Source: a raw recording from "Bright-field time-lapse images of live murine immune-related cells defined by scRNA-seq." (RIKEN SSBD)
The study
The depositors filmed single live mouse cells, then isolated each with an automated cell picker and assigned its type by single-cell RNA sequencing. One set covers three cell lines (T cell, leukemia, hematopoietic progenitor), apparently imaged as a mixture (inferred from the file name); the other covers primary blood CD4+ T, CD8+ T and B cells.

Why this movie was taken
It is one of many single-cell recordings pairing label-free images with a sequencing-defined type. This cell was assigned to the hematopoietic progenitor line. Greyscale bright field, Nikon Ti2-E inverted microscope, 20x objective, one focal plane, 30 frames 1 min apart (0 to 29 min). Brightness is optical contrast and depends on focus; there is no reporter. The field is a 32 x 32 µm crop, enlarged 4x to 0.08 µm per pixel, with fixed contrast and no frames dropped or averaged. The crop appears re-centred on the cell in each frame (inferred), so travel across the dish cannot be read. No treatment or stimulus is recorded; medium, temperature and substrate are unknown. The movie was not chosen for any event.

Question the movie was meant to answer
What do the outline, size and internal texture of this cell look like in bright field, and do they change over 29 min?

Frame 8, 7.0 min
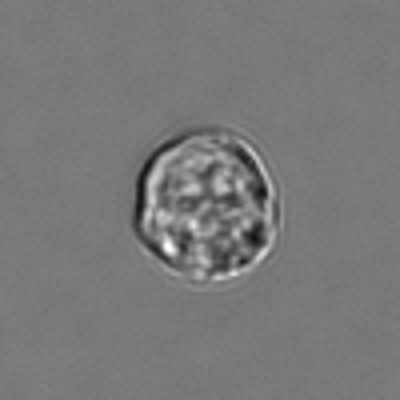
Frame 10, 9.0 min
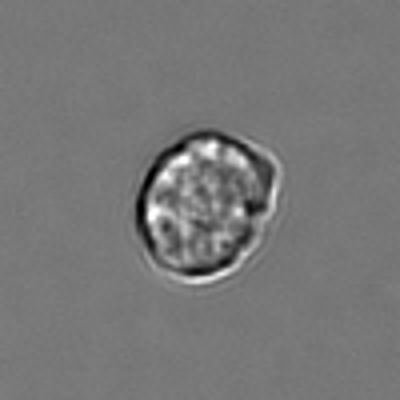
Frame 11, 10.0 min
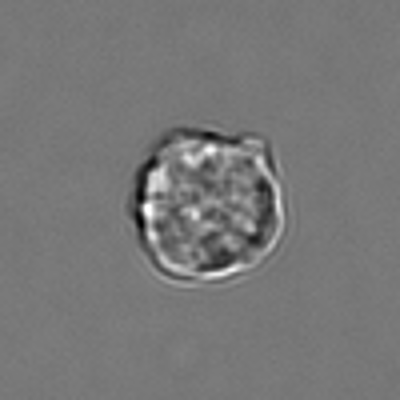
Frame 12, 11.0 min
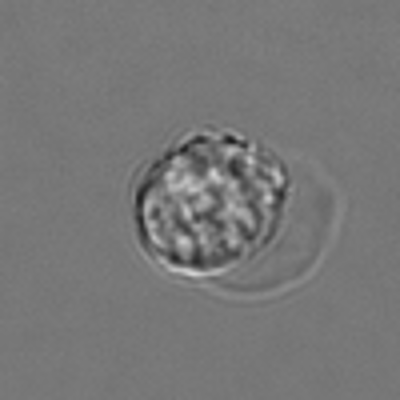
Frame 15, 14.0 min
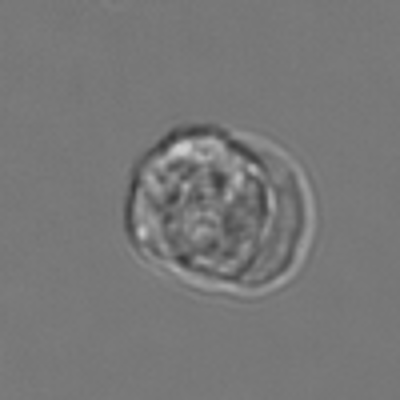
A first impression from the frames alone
Giant clear bubble appears and leaves within two minutes without visible deflation of the body. Seen: at 11 min a thin-walled, nearly medium-like sac about as wide as the body projects 4-4.5 µm from the flank that bulged at 10 min. By 12 min only a fringe about 1 µm deep remains there. Inference: if the sac has similar depth out of plane, it holds a sizeable fraction of a body volume, roughly a quarter. If all of that fluid came from the body, the body's diameter should fall by about 10%, yet it still measures about 11 by 13 µm. The fluid may therefore come partly from outside, through brief water entry or a repaired membrane lesion, or the body may have thinned in height. The sac also needs a large membrane reserve, such as folds or microvilli, that unfolds and is taken back within a minute. A transient leak followed by repair, in a cell that stays refractile for 18 more minutes, would be more surprising than ordinary blebbing.

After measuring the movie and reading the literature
Big clear cell blister, probably an ordinary bleb
One blood-progenitor cell briefly pushed out a large clear blister, followed by smaller clear pockets elsewhere on its edge; the film is not precise enough to say whether the body shrank, so it gives no evidence that fluid came from outside.

The deciding tests cannot be run here: sac depth, dye entry, calcium and sub-minute timing were not recorded. What follows is what flat pictures allow.

The blister is real, as one event in one cell. At 11 min a smooth-walled, nearly empty-looking sac sits on the right and lower-right flank, its wall several noise units above background. Its visible area is about half that of the granular body, 54 against 102 um2. A T cell line movie shows a similar sac; 3 of 3 other progenitor movies and 1 leukemia movie do not.

The event is not over in two minutes. After a fringe at 12 min, clear pockets lie on the upper left at 13 min, the right at 14 min and nearly all round at 16 min. One frame a minute cannot say whether one pocket travels or several form, and rolling or focus may contribute.

The claim that the body did not deflate is not established, and neither is the opposite. Hand tracing gives 12.0, 11.4 and 12.2 um at 10, 11 and 12 min. Automatic area dips 18.5% at 11 min, deeper than any of 20 no-sac frames in this movie and 84 in three others. But one no-sac frame here dips 17.9%, contrast fell at 11 min and a dimming control produces about a third of the dip, and a higher threshold shows only 6.2%. A sac of depth factor 0.25-0.6 would need a 4-9% fall in diameter, a full sphere 16%. The pictures allow a moderately flat sac filled from the body.

Could the data handling have made it? The crop is one focal plane, re-centred and enlarged fourfold by interpolation, with no averaging or dropped frames. Enlargement could not create a 4 um walled pocket, and re-centring only shifts the picture. The single plane does hide depth, and focus can change apparent edges and sudden arrivals.

The best explanation is a large ordinary bleb, about 80%: membrane lifts from the cortex, granule-free cytosol enters, and it retracts or re-forms. The nearest paper opened, PMC6391022, finds blebs filled from inside without a change in total volume. A review gives unfolding invaginations as membrane source, and T-cell blebs come and go within a minute, though far smaller. What is left is an unusually large instance. Leak and repair has no positive evidence; it is ranked low, not excluded. The record does not mention the event, and no linked paper was found.

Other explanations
1. Water entry or a transient lesion with repair (about 5%): for it, only that a fully spherical sac would need more fluid than the body appears to lose, and that body shrinkage is unproven. Against: clear pockets recur at other sites; no swelling, lost granularity or lasting damage is seen. Not excluded, because there was no dye.
2. Focus change or rolling revealing a sac already present above or below the plane (about 10% as main cause, likely contributor): rim polarity changes over 9-17 min, peak contrast falls from 133 to 83 at 11 min, rims stay weak to 16 min. It could explain apparent arrival, loss and position changes, not the existence of the sac.
3. Shed membrane ghost or second cell/debris (about 3%): a small dark speck lies beyond the cell at 12-13 min. Against: the wall joins the body outline and later pockets follow the cell's own edge.
4. Processing artefact (<1%): see full report; a second cell shows a similar sac.
5. Blister of a dying cell (about 1-2%): outline and texture look ordinary from 17 to 29 min, and the record says the cell was typed by RNA; later death is unknown.

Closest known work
NEAREST: PMC6391022 (opened by passages): zebrafish germ cells in vivo; bleb inflation with cytoplasmic inflow and no change of total cell volume, not water from outside. Same: the question raised here. Differs: species, 3D fluorescence, migrating cells. It cites an opposing study reporting volume rise and aquaporins.
PMC9337749 (opened by passages): review; bleb growth uses unfolding membrane invaginations, blebbing cells keep volume, times are tens of seconds.
PMC7028084 (opened by passages): bright field of Arp3-depleted mouse cytotoxic T cells; expansion 19 s, retraction 32 s, about 3 um, about 2% of cell area. Differs: far smaller, none in controls.
PMC4522647 (opened by passages): one very large bleb in confined, non-adherent cancer cells. Differs: stable, confined.
PMC4807848 (opened by passages): rounded cells store several-fold excess surface.
PMC7817837 (opened by passages): calcium rises in expanding blebs, so calcium alone would not show a lesion.
PMC5939956: not in the open collection. 'Circus movement' blebs are recalled only; searches returned no paper on them.
LEFT AS NEW: only an instance, a very large clear bleb in one untreated progenitor-line cell; no new mechanism.

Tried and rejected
Texture-based body segmentation failed at 14-16 min, so bodies were hand-traced, not blind. The automatic gap direction found the 11-min sac (5.2 um, 336 degrees, just below right) but missed the visible 13-16 min pockets because their rims exceed the body threshold; no rotation speed is claimed. The shell score also rises with dim rims and protrusions (leukemia up to 82, T cell up to 198). Automatic body area: a synthetic 10% diameter shrink is found (124.5 to 100.6 um2 at threshold 18), but a dimming control and the no-sac spread show the 11-min dip is not clear proof, and threshold 24 is unusable. I first read the dip as shrinkage and withdrew that after a check. Automatic body area in the T cell movie is too unstable to use.

